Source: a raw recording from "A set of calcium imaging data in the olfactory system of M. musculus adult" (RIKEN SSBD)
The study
In vivo two-photon GCaMP imaging at several stages of the adult mouse olfactory system, comparing activity during nasal airflow (natural breathing, artificial sniffing or continuous flow) and during odors at several dilutions.

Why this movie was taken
It is one of a series pairing odors (acetophenone, guaiacol) with periodic or continuous airflow; this trial is acetophenone 1:100 with continuous airflow (read from file labels). It films mitral/tufted cells in the olfactory bulb, thought to be dendrites in glomeruli (inferred). GCaMP brightens when calcium rises; variant not recorded. Both panels show the same 509 x 24 µm strip. Top, gray: fluorescence. Bottom: dF/F against the mean of 47-52 s (black no change, red +30%, yellow +80%, white +150% or more, blue -25%, cyan -50%), blurred by 4 µm, so fine detail is lost. Frames are 0.106 s apart, each the mean of 3 scans, from 47.0 to 68.8 s of a 76 s recording. Stimulus times are not recorded; odor onset near 54 s is inferred from other trials, and the odor may be pulsed. Motion and bleaching are uncorrected, so drift can mimic signal.

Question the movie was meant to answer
Does fluorescence along the strip change around the inferred odor time, and if so where, in which direction and for how long?

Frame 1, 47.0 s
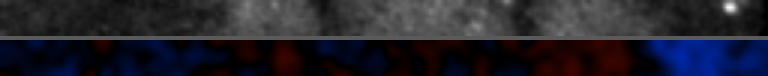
Mitral and tufted cells, the output neurons of the olfactory bulb, are being filmed, probably where their apical dendrites branch inside glomeruli. Sensory neurons expressing the same odorant receptor converge on one glomerulus and release glutamate onto these tufts. Depolarization admits calcium, which GCaMP reports, while local interneurons can suppress the same cells, so an odor may raise or lower the signal. Three brighter patches, roughly 60 to 120 µm wide and separated by darker gaps, fit neighbouring glomeruli in size, though their identity is a guess. The compact bright spot in the dim zone beyond the third patch could be a soma or a dendrite cut in cross-section.

Airflow alone can drive sensory neurons, which are known to be mechanosensitive, and sniffing normally makes bulbar input rhythmic. Continuous flow should weaken that rhythm, so this trial asks how the output cells encode acetophenone without it.

About 7 s before the inferred odor, most of the strip sits near its resting calcium, with small patchy deviations either way. The exception is the dim zone around the bright spot, about 10–15% below its 47–52 s mean. Its calcium may therefore rise spontaneously within the baseline, but tissue drift could produce the same difference, and one frame cannot decide.

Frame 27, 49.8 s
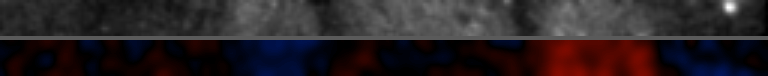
Before the inferred odor, the output cells are already active, and each patch fluctuates largely on its own. The third patch is raised at 48.8 s, near its mean at 49.3 s, and about 12% above it at 49.8 s, while the first patch, raised at 48.4 s, is now slightly below its mean. The dim zone swings from about 12% below to 13% above and back within fractions of a second, so its low value at 47.0 s was part of this fluctuation, not a resting level.

These changes stop near patch borders and differ in sign between neighbours while the bright spot holds its place, which argues against sideways drift, though not entirely against shifts in depth. Each patch rises and falls as one, its two halves moving together, which supports the glomerulus reading: sister mitral and tufted cells share sensory input and, in other studies, are electrically coupled within a glomerulus. Spontaneous bursting or mechanosensory drive from airflow could be the source. An odor response must outlast or exceed these swings.

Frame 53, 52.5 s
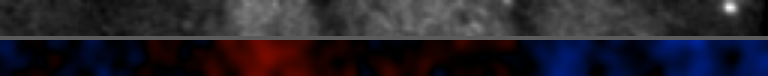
The output cells are still in spontaneous or airflow-driven activity, and each patch keeps its own timing. The third patch falls from about 12% above its mean to about 5% below it within 0.4 s, then makes brief dips of 6–8% at 51.3, 51.9 and 52.5 s. The dim zone dips at 50.4 s, is up by about 8% at 50.6–50.9 s and is low again at 52.5 s, without tracking the third patch. The first patch is slower: mostly a few percent below its mean until 51.7 s, then raised at 52.1 s and, by about 10%, at 52.5 s. The second patch stays within about 4% of its mean.

Separate sensory input to each glomerulus could explain this independence. Neighbours sometimes differ in sign but not consistently, so inhibition between them need not be invoked. The patches also lack the beat of about 0.6 s that paces them under periodic airflow in another trial, so continuous flow has removed the sniff-like rhythm as intended.

The first patch's rise precedes the inferred odor by over a second and is about the size of earlier swings, so it is not yet an odor response.

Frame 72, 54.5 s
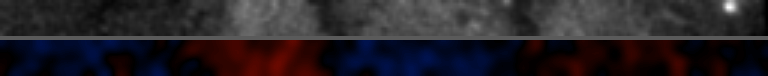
The output cells show no clear odor response yet, although the inferred onset at about 54 s has just passed. The first patch loses its raised calcium by 53.1 s and dips slightly at 53.9 s, so its earlier rise was a transient that ended before the odor, as suspected. Its new rise at 54.5 s is no larger than that one. The third patch recovers from its dip, peaks modestly at 53.1 s and is mildly raised again at 53.9 and 54.2 s, while the dim zone beyond it flips within 0.3 s.

At 54.2 s all three patches are slightly above their means together, but by 54.5 s the second, until now the steadiest, falls weakly below its mean across most of its width. Early odor-driven excitation of the first patch with inhibition of its neighbour through interneurons would look like this, but so would continued spontaneous activity or a small depth shift. Only persistence would favour the odor.

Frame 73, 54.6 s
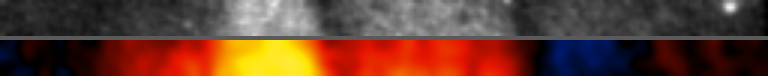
The output cells now show the first change that clearly stands out from their earlier activity, probably the start of the acetophenone response. Within one 0.1 s step, calcium in the first patch jumps from mildly raised to about 80% or more above its mean across its whole width. The second patch swings from slightly below its mean to roughly 30–50% above. Its dip at 54.5 s was therefore not the start of lasting inhibition, as I had suggested it might be.

So abrupt and patch-wide a rise fits sensory axons releasing glutamate together onto many tufts, with calcium entering through NMDA receptors and voltage-gated channels. The third patch falls slightly below its mean, so the drive is selective, as expected if glomeruli differ in receptor; whether interneurons suppress it is unclear. The raised gap and outer flank of the first patch may partly be out-of-focus light. The bright spot stays put, and a depth shift alone is unlikely to explain this size, but persistence is still untested.

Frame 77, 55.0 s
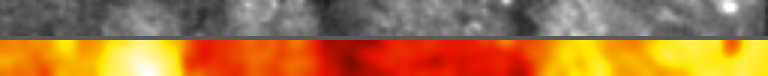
The output cells are recruited glomerulus by glomerulus, probably by acetophenone, with latencies spread over about 0.3 s. After the first patch, its outer flank and the second patch jump at 54.7 s, most of the third patch and dim zone at 54.8 s, and the far end beyond the flank by 54.9 s. The first and second patches both peak near 95%. The flank lights up as a sharply bounded domain about 50 µm wide, locally exceeding 150%, so it is probably a separate glomerulus rather than out-of-focus light from the first patch. The third patch reaches about 100% at 54.9 s, so its earlier dip meant delay, not exclusion.

Different receptor sensitivities could set these latencies; in other work, glutamate onset onto these dendrites varies by more than 0.1 s between glomeruli [PMC8059884]. The outward order might suggest lateral spread, but sharp borders favour separate inputs. By 55.0 s the first and second patches have fallen to roughly 45% and 30%, while the flank remains highest and the far end still rises. Feedback inhibition or brief sensory drive could end the early responses. The bright spot stays put, and staggered timing makes tissue movement an unlikely main cause.

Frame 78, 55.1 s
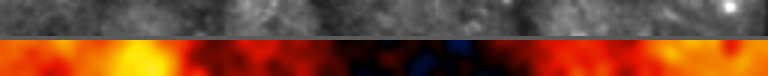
The output cells lose calcium in every glomerulus-like patch except none has yet rebounded, and the fall is staggered much as the rise was. The first and second patches had been falling since 54.8 s, the flank domain, third patch and dim zone since 54.9 s, and the far end only turns now. The second patch has dropped from about 95% to its mean within 0.3 s. The flank has halved in 0.2 s, from about 147% to 74% above its mean, and the third patch has gone from just over 100% to about 30%. The first patch keeps about 20%, and the dim zone and far end stay clearly raised at about 55% and 45%.

Sensory drive that stops, such as an odor pulse ending, or interneuron inhibition within each glomerulus could cut calcium entry in the same order in which it began. The second patch's return is quick for GCaMP, so its drive probably ended sharply. The patches fall out of step and the tissue's fine structure keeps its position, so movement is unlikely to be the main cause, though a small depth shift cannot be excluded. The second patch's response lasted only about 0.4 s; the flank's persists.

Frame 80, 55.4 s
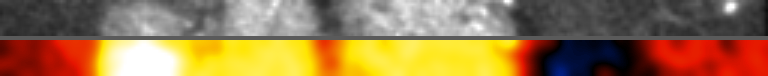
The output cells in the flank domain and the first and second patches fire up again, so their fall at 55.1 s was a pause. Within about 0.2 s the flank climbs back to nearly 150% and the first patch to about 95%. The second patch rises from its mean to about 90%, matching its first peak, so its early end was also only a pause.

The third patch meanwhile drops to its mean or just below, and the dim zone and far end decline to roughly 25–30%. These regions also lagged in the first wave, so two groups of glomeruli probably follow the same rhythm with different delays, with early-group peaks about 0.6–0.7 s apart. Pulsed odor or residual breathing could set that rhythm. Inhibition from the active glomeruli could deepen the third patch's dip, but is untested. Sharp borders and opposite signs, with the tissue's fine structure in place, argue against movement as the main cause.

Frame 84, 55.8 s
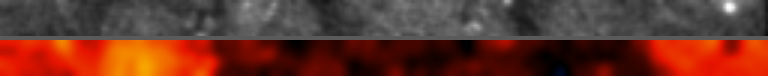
The output cells complete a second activity cycle in the same order as the first, which supports two glomerular groups sharing one rhythm, the later lagging by about 0.1–0.3 s. The second patch peaks just over 100% at 55.5 s, while the dim zone peaks at about 75–90% at 55.6 s. The third patch then reaches only about 40%, against just over 100% before. It begins to recover while the second patch is still at its peak, which weakens my idea that active neighbours held it down.

By 55.8 s all three patches are near their means, whereas the flank domain (about 55%), far end and dim zone (about 30%) stay raised, so calcium clearance or remaining drive differs between domains. The bright spot brightens proportionally less than its surroundings, so the dim zone's signal probably comes from surrounding dendrites.

The steep fall at 55.7 s repeats that of 55.1 s, fitting pulsed sensory drive. The tissue shows no sideways motion in step with the cycle, so breathing-linked movement is an unlikely source.

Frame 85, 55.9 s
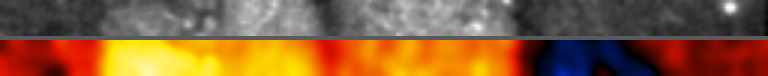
The output cells begin a third activity cycle, about 0.6 s after the second, so the probable acetophenone response now looks like repeated volleys. Within 0.1 s the flank domain climbs from about 55% to 100% above its mean, the first patch from near its mean to about 70%, and the second to nearly 60%. The third patch moves the opposite way, to about 6% below its mean, while the far end and dim zone decline to about 15–25%.

This is the same split as at 55.4 s. The third patch's dip recurs with the rhythm but is only about as deep as its pre-odor swings; delayed sensory drive or inhibition from the early group could both explain it. A beat of about 0.6 s equals the sniff period of the periodic-airflow trials, yet the patches carried no such beat before the odor. Pulsed odor is therefore a likelier pacemaker than residual breathing. The round bodies at the flank's inner border brighten with the volley without shifting, so they are probably cells or processes responding, not tissue moving into focus.

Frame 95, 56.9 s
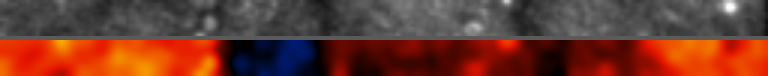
The output cells finish the third volley and fire a fourth, so the probable acetophenone response has now persisted for over 2 s at about 1.7 Hz. In both volleys, the flank domain nears 150% and the second patch slightly exceeds 100%. The first patch reaches about 90%, then only about 70%, and falls early, at 56.2 and 56.7 s, as the third patch (about 45%) and dim zone (70–80%) peak. The far end lags most, peaking at 56.3 and 56.8 s as its neighbours fade. Each glomerulus-like domain thus repeats its own delay and duration, probably reflecting receptor sensitivity and local inhibition.

The third patch dips below its mean at 56.4 s, when its early neighbours are nearly quiet, is lowest at 56.5 s (about 9% below) as they surge, and is back near its mean at 56.6 s when they peak. Its own delayed cycle could produce this, but inhibition from the rising neighbours is not ruled out. By 56.9 s the first patch sinks about 6% below its mean, a slight undershoot that could reflect feedback inhibition or a pause in ongoing input.

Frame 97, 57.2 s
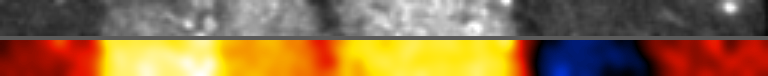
The output cells launch a fifth volley about 0.6 s after the fourth, so the probable acetophenone drive still recurs at about 1.7 Hz with the same early group leading. Within 0.3 s the flank domain climbs from about 50% to 115–125% above its mean, the second patch from weakly raised to about 90%, and the first patch from its slight undershoot to about 60%. The undershoot was therefore brief, and any inhibition behind it did not prevent the next volley.

The late group fades meanwhile: the far end and dim zone fall to roughly 20–25%. The third patch is already below its mean at 57.1 s, when its early neighbours have barely begun to rise, and sinks to about 9% below as they surge. Its dip thus starts with its own lapsing drive, and neighbours may or may not deepen it. The far end falls as the flank rises across a sharp border, which supports separate glomeruli.

The flank's inner margin, with its round bodies, reached only about 90% in the first volley but now matches or exceeds the core, so the active domain has widened to about 75 µm. Guaiacol drives the core strongly and the margin weakly in other trials, so the margin is probably a separately tuned domain with cell bodies at the border.

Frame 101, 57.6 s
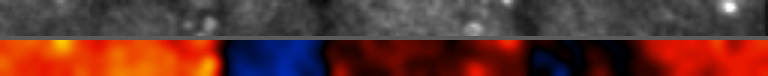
The output cells finish the fifth volley in the usual relay order. The first patch is already declining at 57.3 s, when the flank domain (about 140%) and second patch (about 105%) peak. The third patch (about 45%) and dim zone (70–85%) peak at 57.4 s, then the far end (about 50%) at 57.5 s. At 57.4 s the early group falls while the late group rises, which one shared depth shift cannot easily produce. The drop that follows keeps the same order, and the tissue's fine structure does not move with it.

The first patch leads, fades early and by 57.6 s sinks about 11% below its mean, deeper than the 6% of the previous cycle, while the flank beside it stays about 45% raised. An undershoot that deepens in one glomerulus-like domain fits inhibition by its own periglomerular interneurons, or a pause in its ongoing sensory drive; calcium clearance alone would only return it to baseline. The third patch's responses have stayed at 40–45% since the first volley, perhaps through receptor adaptation or sustained inhibition.

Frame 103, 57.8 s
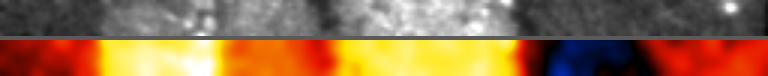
The output cells fire a sixth volley about 0.6 s after the fifth, so the probable acetophenone drive has now persisted for over 3 s. The early group again leads: within 0.2 s the flank domain climbs from about 45% to 115–135% above its mean and the second patch from about 10% to 100%. The second patch repeats almost the same peak in every volley, which argues against bleaching or general fatigue of the sensory drive.

The first patch rises from its undershoot to only about 48% so far, against 95% in the second volley. If it peaks here, its response is shrinking while its neighbour holds, which would fit adaptation of its own receptor type or local inhibition building up.

The far end falls from about 50% to 20% as the adjoining flank rises, again opposing a single shared depth shift. The third patch dips about 5–10% below its mean, its usual phase, and the dim zone may already be starting to recover.

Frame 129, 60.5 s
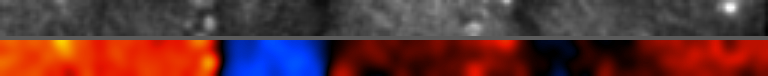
The output cells complete the sixth volley and fire four more, still about 0.6 s apart, so the probable acetophenone response reaches ten volleys, the last peaking near 60.3 s. The relay between glomeruli is unchanged: the third patch (about 30–40%) and dim zone (about 60–70%) peak roughly 0.1 s after the second patch, and the far end about 0.2 s after it. Such even spacing for so long fits odor delivered in pulses.

The domains adapt differently. The second patch still reaches about 95–100% each time, whereas the flank's peaks slide from about 125% to 100%. The first patch's peaks shrink from about 45–50% to 26%, and its troughs deepen from about 14% to 24% below its mean by 60.5 s. Its active phase is thus weakening within a continuing rhythm, which fits growing local inhibition or waning sensory drive. Movement is less likely, because the adjoining flank never falls below about 35%. That raised floor suggests calcium is not cleared between volleys, or that some drive persists. The third patch, too, dips slightly deeper, to 11–15% below its mean.

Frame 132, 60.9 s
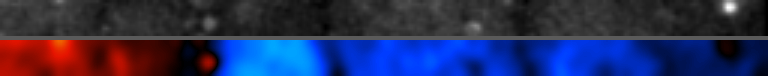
The output cells lose calcium in every glomerulus-like domain, and no new volley interrupts the fall, so the probable acetophenone drive may be ending or skipping a cycle. Over about 0.4 s the flank domain sinks from about 35% to 10–15% above its mean, the second and third patches reach about 20–22% below theirs, and the dim zone drops from about 20% above to 9% below. This fall starts out as steep as those between volleys, so the earlier drops probably also marked calcium entry stopping; what differs is that the rescue by the next volley is missing. The small round bodies stay in place, so movement is a weak explanation.

Clearance alone would stop at the mean, so the undershoot suggests that ongoing pre-odor activity is also lost, through withdrawn sensory input or broad inhibition. The first patch goes furthest, to about 39% below, after sinking deeper with each recent cycle, so a cause of its own probably adds to the shared one. The flank's raised floor was not fixed either. A round body at its border, possibly a tufted cell soma, is still raised, perhaps clearing calcium more slowly.

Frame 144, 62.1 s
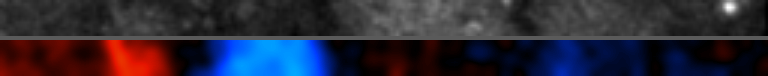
The output cells stop firing volleys: 1.2 s pass without one, two full cycles of the earlier rhythm, so the probable acetophenone drive has most likely ended, about 6 s after the first volley. The second patch recovers from about 20% below its mean to near it by about 61.5 s. The third patch recovers to within about 10%, and the dim zone stays slightly below its mean with smaller swings than before the odor.

The first patch alone stays 33–39% below its mean throughout, so something local to it persists: lasting periglomerular inhibition, or less glutamate from its sensory axons. In other work, suppressed calcium in these dendrites nearly always came with a suppressed glutamate signal [PMC8059884], which favours reduced input. Bleaching would not spare its neighbours.

The flank domain remains raised and edges up from about 12% to 24%, while the far end fades; residual drive or slow uneven drift could explain this. The round body at the flank's border returns to baseline by about 61.3 s, consistent with slower calcium clearance.

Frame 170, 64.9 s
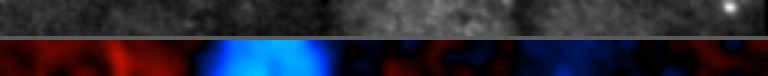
The output cells fire no further volleys, while the first patch remains suppressed. It has held about 33–43% below its mean for about 4 s since 60.9 s, without a clear turn toward recovery, and is now among the darkest parts of the strip. Its spontaneous swings, about 3% before the odor, have also shrunk to about 0.5%, so ongoing activity in this glomerulus-like domain has probably been lost, through lasting periglomerular inhibition or quieter sensory axons. The same patch is suppressed just as deeply after another acetophenone trial but not after guaiacol, and the second patch is near baseline. These make bleaching or depth drift unlikely.

The flank domain settles from about 24% to 10–15%, mostly between 62.6 and 63.1 s, so the small rise I noted at 62.1 s did not last. A narrow oblique band at its outer edge stays highest, perhaps a slowly clearing dendrite or an edge displaced by drift. The third patch stays mostly a few percent low, but the dim zone dips by about 15% at 63.3 s and is 6% above its mean at 64.0 s, so ongoing activity close to its pre-odor strength has returned there.

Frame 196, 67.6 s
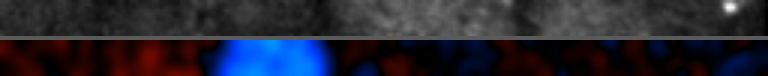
The output cells beyond the second patch continue their ongoing activity, while the first patch stays suppressed. The third patch lies between its mean and about 9% below until 66 s, is 6–9% above it at 66.3–66.4 s and slightly below by 66.7 s. The dim zone drifts from about 5–9% below its mean around 66.3–66.7 s to about 6% above at 67.2 s. The two do not oppose each other consistently, and their swings are nearly as large as before the odor, so spontaneous or airflow-driven input again acts on each domain separately.

The first patch holds at about 42% below its mean until 66.3 s, then eases to about 33% by 67.6 s, perhaps the start of recovery. Such slow change fits lasting local inhibition or a slow return of sensory input; repetition in another acetophenone trial makes depth drift a weaker explanation. The flank domain subsides to about 8% above its mean, and its oblique band fades by 67.6 s.

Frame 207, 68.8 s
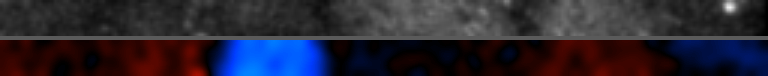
The output cells end the film in weak ongoing activity, with the first patch still suppressed about 8 s after the volleys stopped. It goes from about 36% to 31% below its mean in the last second, continuing a slow recovery. This fits lasting local inhibition or sensory input that is only gradually returning, better than drift, because the same slow easing follows acetophenone in another trial.

The third patch and dim zone dip together at 67.8 s, by about 7–8%. They differ in sign at 68.8 s, when the third patch is raised by about 7% and the dim zone is slightly low. Spontaneous or airflow-driven input to separate glomeruli could cause these swings, which are far smaller than the volleys and about the size of those before the odor.

The flank domain stays about 5–10% raised. Its oblique band reappears faintly from 68.2 to 68.6 s, so it is not simply decaying; a shifting tissue edge or renewed dendritic activity could explain it.

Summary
Mitral and tufted cells relay odor input from the glomeruli, where sensory axons excite their dendrites and local interneurons can suppress them. GCaMP reports the resulting calcium changes. From 47.0 to 54.5 s, glomerulus-like domains fluctuated independently by up to about 13%, through spontaneous activity or airflow-driven input, without a sniff-like beat. At about 54.6 s the first and second patches rose abruptly; by 55.0 s every domain had been recruited, with the flank domain locally exceeding 150%. Ten volleys followed, about 0.6 s apart (1.7 Hz). The first and second patches and flank led; the third patch and dim zone followed by about 0.14 s and the far end by about 0.22 s. The second patch kept reaching about 100%, the flank declined from about 150% to 100%, the third patch fell to about 40% after its first volley, and the first patch shrank from about 95% to 26% while its troughs deepened. The last volley peaked near 60.3 s. Most domains returned near baseline within about 1–2 s and resumed small fluctuations, but the first patch stayed 30–43% below its mean to the end at 68.8 s.

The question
The movie answers this largely. Fluorescence clearly changes, starting at about 54.6 s, shortly after the inferred onset. All domains rise, including the far end and dim zone, in volleys lasting about 6 s (compare 47.0 with 55.0 s). Direction then diverges: at 57.6 and 60.5 s the flank is raised while the first patch is below its mean. That patch remains suppressed for about 8 s after the volleys, whereas the flank stays only slightly raised (68.8 s). A second acetophenone trial repeats the volleys, lags and suppression, while guaiacol trials drive the flank and second patch but neither excite nor lastingly suppress the first, so acetophenone is the probable cause. Stimulus times are unrecorded and there is no odor-free control. The tissue shows no sideways motion in step with the volleys; small depth shifts are not measured.

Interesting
1. Glomerulus-like domains repeat a fixed relay every 0.6 s despite continuous airflow. The interval equals the sniff period of the periodic trials, and the beat is absent before and after the odor, so odor pulses are the likely pacemaker, more than residual breathing. Receptor sensitivity could set the delays. I am confident of the order, less so of the cause. Record respiration and odor valve times, vary concentration, and image sensory axons alongside.

2. The first patch switches from excitation to lasting suppression, and its spontaneous fluctuations nearly vanish. This could be periglomerular inhibition or quieter sensory axons; elsewhere, suppressed calcium nearly always came with a suppressed glutamate signal [PMC8059884]. Confidence in the suppression is fairly high, because it repeats with acetophenone and is missing with guaiacol; its mechanism is open. Block GABA receptors locally, and image axonal calcium or glutamate release.

3. Response strength diverges: the third patch falls from about 100% to 40% after one volley, the flank fades slowly, and the second patch barely changes over ten. Receptor-specific adaptation or unequal inhibition could explain it. Confidence in the pattern is fairly high, since the other acetophenone trial shows it too; the cause is untested. Compare repeated pulses at several dilutions and intervals, with axonal imaging.

